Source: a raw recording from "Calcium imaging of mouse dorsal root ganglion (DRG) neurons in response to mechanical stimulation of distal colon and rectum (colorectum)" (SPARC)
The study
The authors image whole DRGs ex vivo, still connected to the colorectum, to characterise how colorectal sensory neurons respond to mechanical and chemical stimuli and where they lie in thoracolumbar and lumbosacral ganglia.

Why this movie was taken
It is one of many recordings across mice, ganglia and stimuli, not chosen for what it shows. L2 DRG, female mouse, 18.2 weeks, saline group (not explained further). VGLUT2 sensory neurons express GCaMP6f (brighter when calcium rises). Stimulus, read from the file name: mucosal shear, fluid flow along the colorectal lining (20-30 ml/min in the record); onset times not recorded. Only a small share of a ganglion's neurons serve the colon. Widefield; 175 frames, 0 to about 35 s (timed from this mouse's other recordings), one frame in 12 kept, so brief events can be missed. Scale unknown. Top: fluorescence as deposited, reduced in size. Bottom: same field, aligned, each spot's rise over baseline relative to its surroundings (black none, white 4%), lightly smoothed, one contrast throughout; it hides field-wide changes, and focus shifts, movement or debris can light it up. Rings or crescents during tissue shifts are probably dust on the optics.

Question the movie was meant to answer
Do any neurons in this ganglion change calcium during mucosal shear, and if so which and when?

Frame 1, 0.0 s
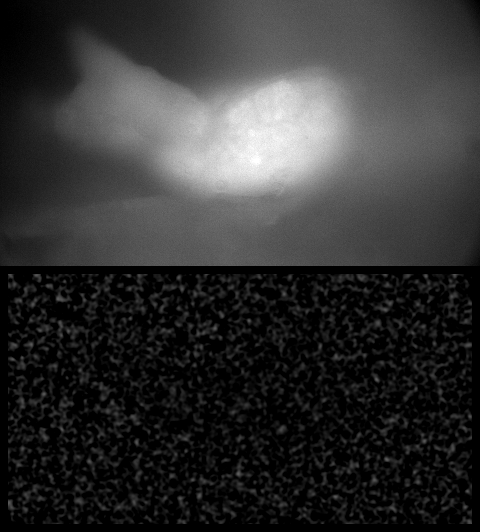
The L2 ganglion houses the cell bodies of sensory neurons whose axons split, one branch running out to the periphery and the other into the spinal cord. A few of these neurons reach the colorectum, where fluid sliding over the mucosa may deform their endings and open mechanically gated channels. If that triggers spikes, they travel up the axon and, on invading the soma, open voltage-gated calcium channels; GCaMP6f then brightens within a fraction of a second and fades more slowly. The experiment asks which somata, if any, light up this way during shear.

At present the ganglion looks quiet. Its densely packed VGLUT2 neurons make it the brightest tissue, with rounded, soma-sized spots standing out of a hazy glow from cells above and below focus, while the paler tissue continuous with it is probably nerve or root, rich in axons and poor in cell bodies. A few somata are brighter than their neighbours, but this may reflect more indicator, better focus or higher resting calcium, so it is not evidence of firing; the brightest one already sits at the ceiling of the fluorescence panel, so further brightening there would not show. The rise-over-baseline map shows only fine grain, somewhat weaker over the ganglion than over cell-free areas, with no soma standing out. Whether flow has begun cannot be told from this frame.

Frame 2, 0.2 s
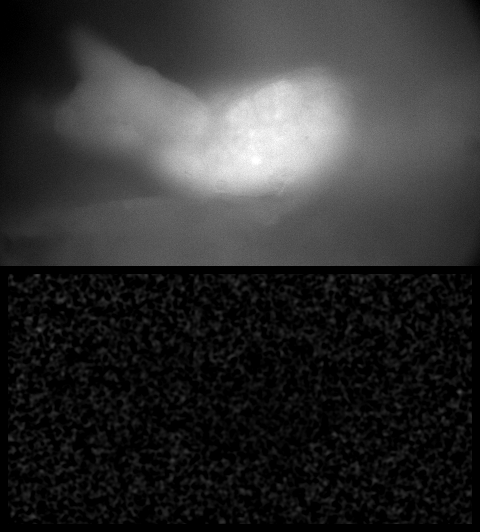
The ganglion's neurons stay at rest over this fifth of a second: no soma brightens above its neighbours, and the same few somata that stood out at the start keep their place and brightness. That persistence fits a standing difference in indicator level, focus or resting calcium better than a burst of firing, which would be expected to change as calcium entered and was cleared. The rise-over-baseline map again holds only fine grain that reshuffles between the two moments and is no stronger over the ganglion than over cell-free surroundings, so it reports camera noise rather than calcium.

GCaMP6f is quick enough that a volley reaching a soma could have begun to show within this interval, but a single spike might raise the signal too little to clear this haze. The silence therefore argues only against strong somatic firing in the visible cells now; it does not say whether shear has started.

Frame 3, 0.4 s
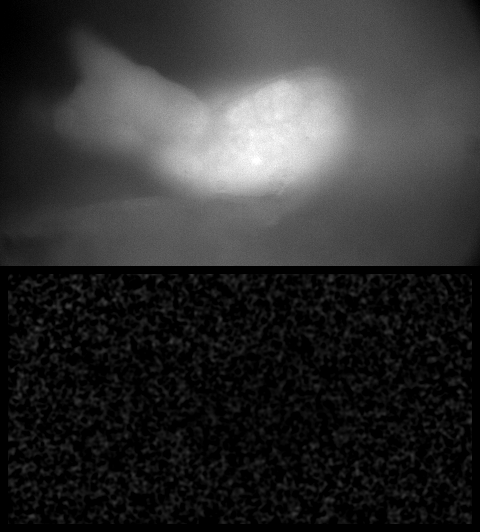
The ganglion's neurons still show no calcium response: no soma rises above its neighbours, and the brighter cell bodies hold their intensity for a third sampled moment. The grain in the rise-over-baseline map has rearranged again without any soma-sized spot persisting, and it stays fainter over the ganglion than over the dim surroundings. Photon noise would do this, being proportionally smaller where GCaMP6f fluorescence is strong, whereas firing neurons would add signal there.

The lower noise makes a strong burst in a well-focused soma harder to miss, although haze from out-of-focus cells still dilutes each neuron's own change. The quiet could mean that shear has not begun, or that the few colonic neurons here are unresponsive, firing too weakly or out of focus; these frames cannot separate those possibilities.

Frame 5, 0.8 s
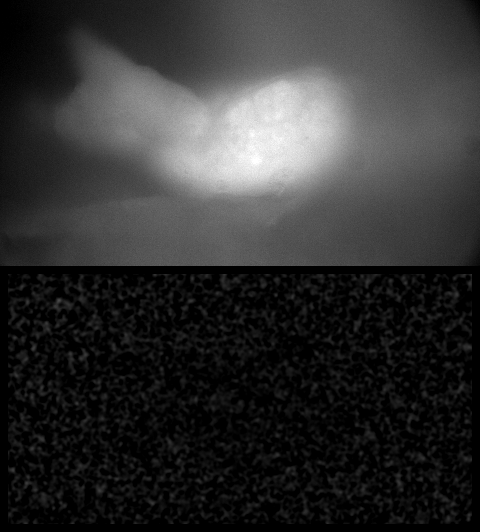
The ganglion's neurons remain at their resting calcium level, with no soma gaining on its neighbours across these 0.4 s and the brighter cell bodies unchanged. The longer interval adds a little to the earlier silence. GCaMP6f fades more slowly than it rises, so a neuron starting to fire repeatedly would be expected to stack its calcium transients into a spot that persists or grows from one moment to the next, and no such spot appears over the ganglion.

The only patch above the grain is a faint one, a rise of about 1%, just outside the dim tip of the paler tissue and away from the soma-rich region. It does not stay put: it appears at 0.6 s and by 0.8 s lies roughly a soma's width away. A cell filling with calcium would brighten in place, so something moving beside the tip, or noise, explains it better than a firing cell body. A strong new bout of firing in the well-focused somata is therefore unlikely so far, but isolated spikes are not excluded.

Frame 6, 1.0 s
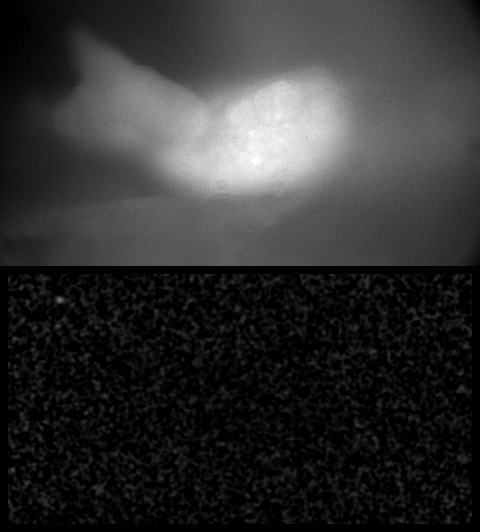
The ganglion's cell bodies still show no calcium response: none rises above its neighbours in this fifth of a second, and the standing bright somata are unchanged.

The one real change lies elsewhere. The faint patch by the dim tip of the paler tissue has sharpened in its second position into a compact spot, a rise of about 1.5% and now clearly above the grain, so it is more than noise. Its growth at one place since 0.8 s would suit a GCaMP6f transient, but it came there from a neighbouring position and sits just outside the tissue edge, away from the soma-packed region, where no cell body can be made out. The baseline there is low, so very little added light gives a visible fractional rise. A particle or loose strand moving beside the tip is therefore more likely than a firing neuron; a displaced soma or an axon bundle is possible but unsupported. Nothing here yet points to a shear response.

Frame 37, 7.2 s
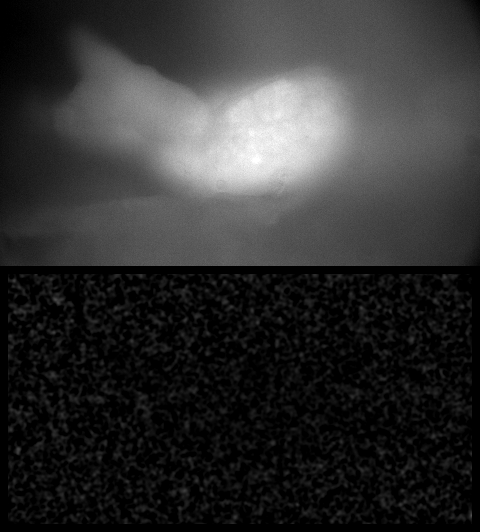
The ganglion's neurons stay at rest through these six seconds, but their tissue does not stay still. From about 5.2 to 6.4 s the ganglion, the nerve and the tissue beneath slide together by less than a tenth of a soma's width and hold the new position. Fluid starting to move through the attached colorectum could tug the preparation this way, so this may mark flow onset, though a muscle contraction or bath disturbance could do the same. No soma brightens during or just after the slide, and the standing bright cell bodies look the same at 7.2 s as at 1.0 s. A soma-sized rise of about 3% should have been visible; weaker firing would not.

The spot by the dim tip now looks even less like a neuron. It alternates between two positions about a soma's width apart, roughly once a second, with a dark patch left where it is not. Calcium entering a cell would brighten and fade in place. It already does this before the slide, so it does not follow it. Something rocking beside the tip fits better than a displaced soma or a fixed axon bundle.

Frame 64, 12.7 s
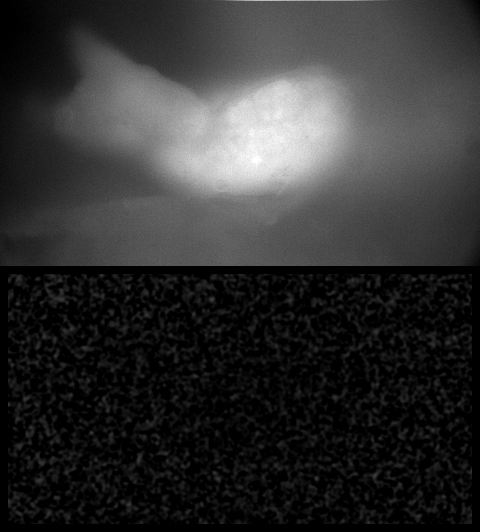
The ganglion's neurons are still at rest at 12.7 s. The standing bright somata keep their places and relative brightness, and no soma-sized rise emerges from the noise over the cell-rich region at any moment since 7.2 s. The whole preparation jerks briefly and springs back at 9.5, 10.1 and 11.1 s, as pulses of flow or small contractions might make it do, yet no cell body brightens with the jerks. A neuron that began firing steadily should have stayed calcium-loaded, so a strong new response in a well-focused soma is unlikely; weak firing remains possible.

If flow is already on, silence would not be surprising. In other mouse work, afferents tuned to light mucosal stroking make up about 4% of mechanosensitive afferents in the splanchnic pathway, which feeds thoracolumbar ganglia, against 25% in the pelvic pathway (PMC6288476). L2 may therefore hold few or no shear-sensitive cells, though that is a guess.

The spot by the dim tip goes on swapping between its two positions about once a second, which supports motion rather than calcium.

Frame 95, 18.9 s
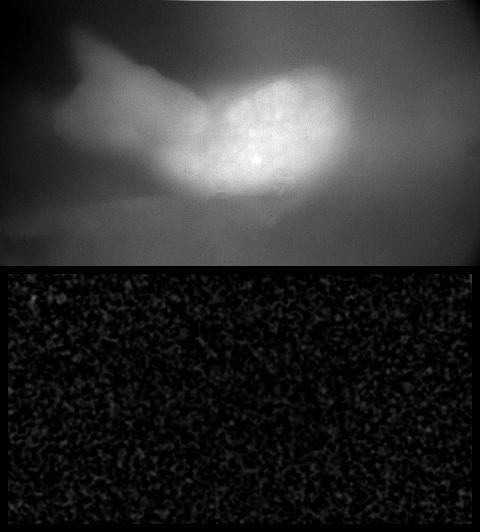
The ganglion's neurons are still at rest at 18.9 s, just past the middle of the recording. The standing bright somata have not gained on their neighbours since 12.7 s, and no soma-sized rise appears over the cell-rich tissue at any moment in between. The preparation jerks twice more, at 12.9 and 14.1 s, and then steadies, again with no cell body brightening. No visible neuron therefore shows a step up in calcium, or a transient large enough to clear the haze. A neuron already firing steadily before the first frame could be absorbed into its own baseline and look merely bright, so only a change in firing is argued against.

Beside the dim tip, the spot keeps alternating about once a second: a patch at 18.5 s has faded by 18.7 s and returns displaced at 18.9 s. Calcium in a fixed cell would not change place, so motion remains the better explanation.

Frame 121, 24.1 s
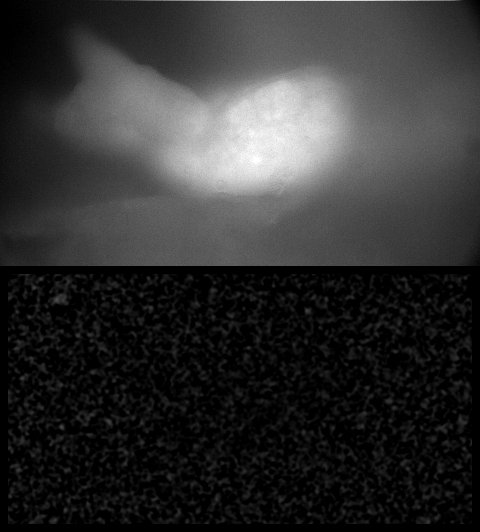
The ganglion's neurons are still at rest at 24.1 s: the standing bright somata have kept their brightness relative to their neighbours since 18.9 s, and no soma-sized rise emerges over the cell-rich tissue at any moment between. The preparation itself lies still, with no jerk or slide. If shear is under way, it has left no lasting calcium rise in a well-focused cell body, nor any transient of about 3% or more; weak firing or out-of-focus cells could still be missed.

The spot by the dim tip continues its one-second alternation. It holds one place at 23.5 and 23.7 s, has faded there by 23.9 s as a patch begins about a soma's width away, and at 24.1 s shines only in the second place. The regular change of place argues against a fixed cell or axon, so something rocking beside the tip probably explains it.

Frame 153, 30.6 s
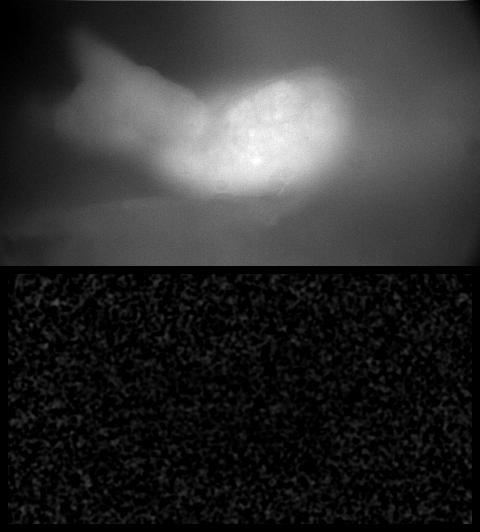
The ganglion's neurons stay at rest through the one abrupt mechanical event of this interval. At about 26.7 s the whole preparation slips within 0.2 s, by less than a tenth of a soma's width, then creeps a little further. The slip runs opposite to the slide that began near 5.2 s. Flow stopping and releasing its pull on the colorectum would do this, as would a muscle relaxing, so it may mark the end of shear. No soma brightens with it: the standing bright somata keep their relative brightness to 30.6 s, and the faint curved marks that strengthen afterwards by the ganglion's edge are probably dust on the optics. Weak firing under the haze remains possible.

The spot by the dim tip resembles a calcium transient near the end, bright in one place at 29.8 and 30.0 s, fading by 30.2 s and gone by 30.4 s. Yet this is one beat of its regular alternation, for a faint patch appears in the other position at 30.6 s, so rocking remains likelier than an axon bundle.

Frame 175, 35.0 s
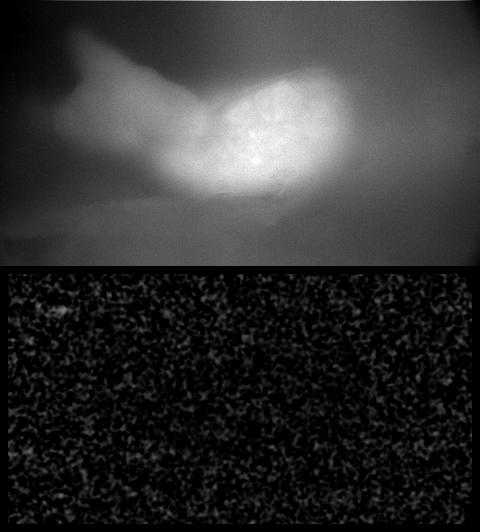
The ganglion's neurons end the recording at rest: the standing bright somata have kept their brightness relative to their neighbours since 30.6 s, and no soma-sized rise emerges over the cell-rich tissue at any moment since. The tissue keeps the position it slipped to at 26.7 s. The speckle at 35.0 s is coarser and stronger than 0.2 s earlier, but it rises across the whole field, including cell-free areas, so it is probably noise in the final frame rather than neurons firing together.

The spot by the dim tip continues its alternation more weakly, barely above the grain around 34.2 s, then returns at 35.0 s as an elongated, uneven patch. It adds nothing for an axon bundle over motion.

For the question asked, no visible neuron shows a convincing calcium response. If the slide near 5.2 s and the slip at 26.7 s are flow starting and stopping, shear probably did fall inside these 35 s and the visible L2 neurons did not answer it. Weak firing, colonic cells out of focus, or flow absent after all would look the same.

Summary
The L2 ganglion holds the cell bodies of sensory neurons, a few of which reach the colorectum. There, mucosal shear may open mechanically gated channels; the resulting spikes travel up the axon, invade the soma and admit calcium, and GCaMP6f brightens. In this movie that chain produced no visible somatic response. From 0 to 35.0 s the same few bright somata stood out from the haze, and no soma-sized rise emerged from the noise over the cell-rich tissue in any kept frame, about five per second.

The preparation did move. It slid by a small fraction of a soma's width from about 5.2 to 6.4 s, jerked five times between 9.5 and 14.1 s, and slipped back abruptly at 26.7 s. A second shear recording of this ganglion slips the same way at about 26.6 s, so these shifts probably reflect flow starting and stopping, although nothing in the record confirms it.

The only recurring signal lay just outside the dim tip of the paler tissue, probably nerve or root. It alternated about once a second between two neighbouring positions throughout. It does the same in the other shear recording and in two distension recordings of this ganglion, so it is neither a shear response nor a passing particle; something rocking beside the tip explains it better than calcium in an axon bundle.

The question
The movie answers this largely in the negative for the cells it can show. No visible neuron shows a convincing calcium change, so I can name neither a responder nor a response time. Artificial soma-sized transients of 3% added to the fluorescence were all recovered, most at 2% and none at 1%. An L6 ganglion from another saline mouse shows, during shear, several somata rising 2 to 3%, some within the first 4 to 7 s, so responses of that kind would have been seen here. This argues against a strong change in firing in well-focused cells. It does not show that L2 lacks shear-sensitive neurons: onset is inferred rather than recorded, and weak firing, out-of-focus cells, the brightest soma (clipped in the fluorescence panel) or ganglion-wide changes could be missed. A silent L2 would fit other work in which mucosal afferents are about 4% of mechanosensitive splanchnic afferents but 25% of pelvic ones (PMC6288476).

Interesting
1. Two kinds of movement appear. The slide and slip may time the stimulus; a recorded valve signal would settle this. The one-second rocking is shared by shear and distension recordings, so the shear flow does not drive it. Bath perfusion or muscle is a guess, and the true rate could be faster than the sampled one. Stopping the perfusion, or relaxing muscle with nifedipine, would separate these.

2. A few somata stay brighter than their neighbours throughout. They could express more indicator, lie in better focus, or hold higher resting calcium, including from steady firing. The persistence is clear; the cause is not. A calcium-insensitive co-marker, refocusing, and silencing spikes with tetrodotoxin plus a blocker of resistant sodium channels would help.

3. The ganglion shows no obvious spontaneous somatic transients. Its neurons may be genuinely quiet, since spontaneous firing is rare in healthy sensory neurons (PMC11017743), or the haze may hide single spikes. I have low confidence in choosing. Stimulating the nerve with counted pulses would set the detection limit, and high potassium would confirm that cells and indicator can respond.

